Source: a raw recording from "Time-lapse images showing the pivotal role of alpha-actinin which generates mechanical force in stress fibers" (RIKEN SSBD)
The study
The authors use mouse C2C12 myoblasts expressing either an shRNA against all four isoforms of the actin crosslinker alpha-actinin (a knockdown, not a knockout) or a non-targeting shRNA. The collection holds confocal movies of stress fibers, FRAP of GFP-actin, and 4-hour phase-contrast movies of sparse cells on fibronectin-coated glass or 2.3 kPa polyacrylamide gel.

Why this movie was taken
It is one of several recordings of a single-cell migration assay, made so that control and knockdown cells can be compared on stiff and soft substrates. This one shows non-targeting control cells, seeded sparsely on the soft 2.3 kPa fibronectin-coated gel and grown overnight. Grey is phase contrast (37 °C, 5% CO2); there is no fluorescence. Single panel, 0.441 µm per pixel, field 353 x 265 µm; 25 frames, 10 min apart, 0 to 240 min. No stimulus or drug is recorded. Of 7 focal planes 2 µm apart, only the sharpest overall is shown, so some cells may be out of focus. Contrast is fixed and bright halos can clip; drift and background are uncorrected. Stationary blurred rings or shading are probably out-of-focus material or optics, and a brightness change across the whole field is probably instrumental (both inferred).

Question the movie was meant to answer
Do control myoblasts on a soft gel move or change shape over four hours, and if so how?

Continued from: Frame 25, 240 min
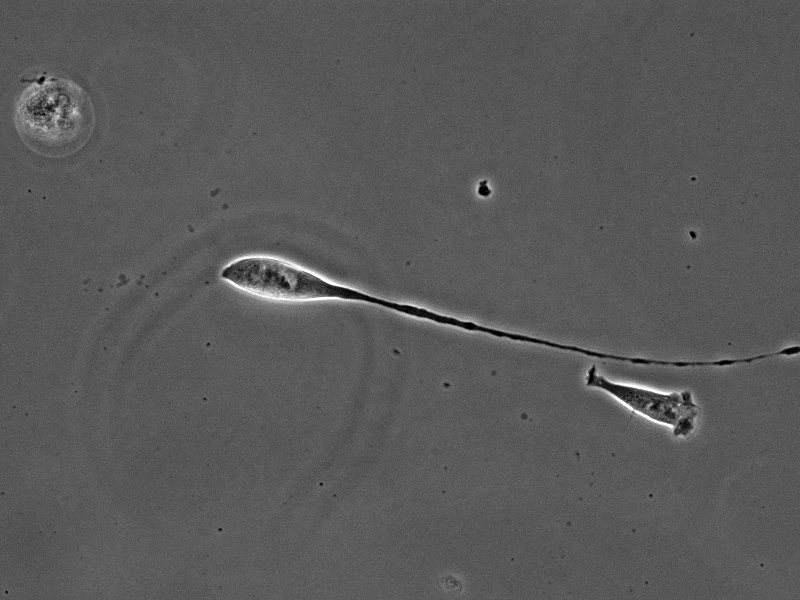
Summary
Control myoblasts on the soft gel extend lamellae, pull their bodies after them and contract again; in such cells actin assembly, fibronectin adhesion and myosin II normally drive this. Here most fronts soon ruffled or withdrew. Weak adhesion and myosin II pull probably explain this, but phase contrast shows neither directly.

The main cell kept a long tail that ran out of the field throughout and probably tethered it. From 0 to 50 min its nucleus moved roughly 30 µm forward as two fronts spread and collapsed. Between 60 and 160 min protrusion continued with little net travel, and a veil ran outward along the tail around 80–100 min. From about 190 min the last front failed and the cell contracted into a compact, frontless body by 240 min.

The second cell advanced until about 70 min and freed its rear. Its nucleus slid back from 80 min, its front recoiled at 110 min, and it then partly re-extended. Its nucleoli broke up by 140 min, it rounded at 150–160 min and showed a furrow by 170 min. The daughters were still joined at 190 min and visibly apart by 200 min. The one still in view respread, made a flank its new front by 230 min and crawled on, while its abandoned front ruffled again at 240 min.

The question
Yes: these myoblasts both move and change shape. The movie answers this clearly for these cells, but only partly for control cells in general. The main cell changes from a two-front, flattened shape (0, 50 min) to a spindle (140 min) and then a compact, tailed body (200, 240 min). Its nucleus moves forward and back, ending only about 5–6 µm from its starting place, so start and end positions alone would hide its travel. The visible daughter moves roughly 35 µm between 200 and 240 min. Two initial cells, one dividing and often partly out of view, are too few to define typical speed, and the division itself causes much of the second cell's shape change. Without matched knockdown and glass movies, neither alpha-actinin's role nor an effect of softness can be inferred.

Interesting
1. The main cell's fronts sometimes alternate: one spreads as the other shrinks (10, 30–40, 120 min). They may share limited Rac activity, actin or membrane tension. But both grew at 50 min and both shrank at 70 and 130 min, and the sizes of the two fronts show no clear correlation over the first 140 min, so independent cycles are equally possible. A Rac biosensor, or local photoactivation of Rac at one front, would test whether one inhibits the other.

2. The main cell's tail is mostly smooth at 0 min but beaded by 200–240 min as the body contracts. This could be pearling under altered membrane tension, loss of cortical or microtubule support, or displaced cytoplasm. The outer tail also roughly doubles in optical darkness, which favours added cytoplasm. Beading is fairly certain, its mechanism a guess. Membrane and tubulin labels, with laser severing of the tail, could separate these.

3. The second cell briefly became narrow and lost its front at 110 min, about 40 min before rounding. In HeLa cells, adhesions shrink in G2 as CDK1 is inhibited, hours before mitosis (PMC6122981), so this could be early preparation for mitosis. Confidence is low: the cell re-extended by 130 min, the interphase main cell retracts similarly, and two dividing cells in another control recording stayed spread until about 10 min before collapsing. The nucleolar break-up at 140 min is the firmer sign of mitotic entry. A FUCCI reporter with labelled paxillin in many cells would test the link.

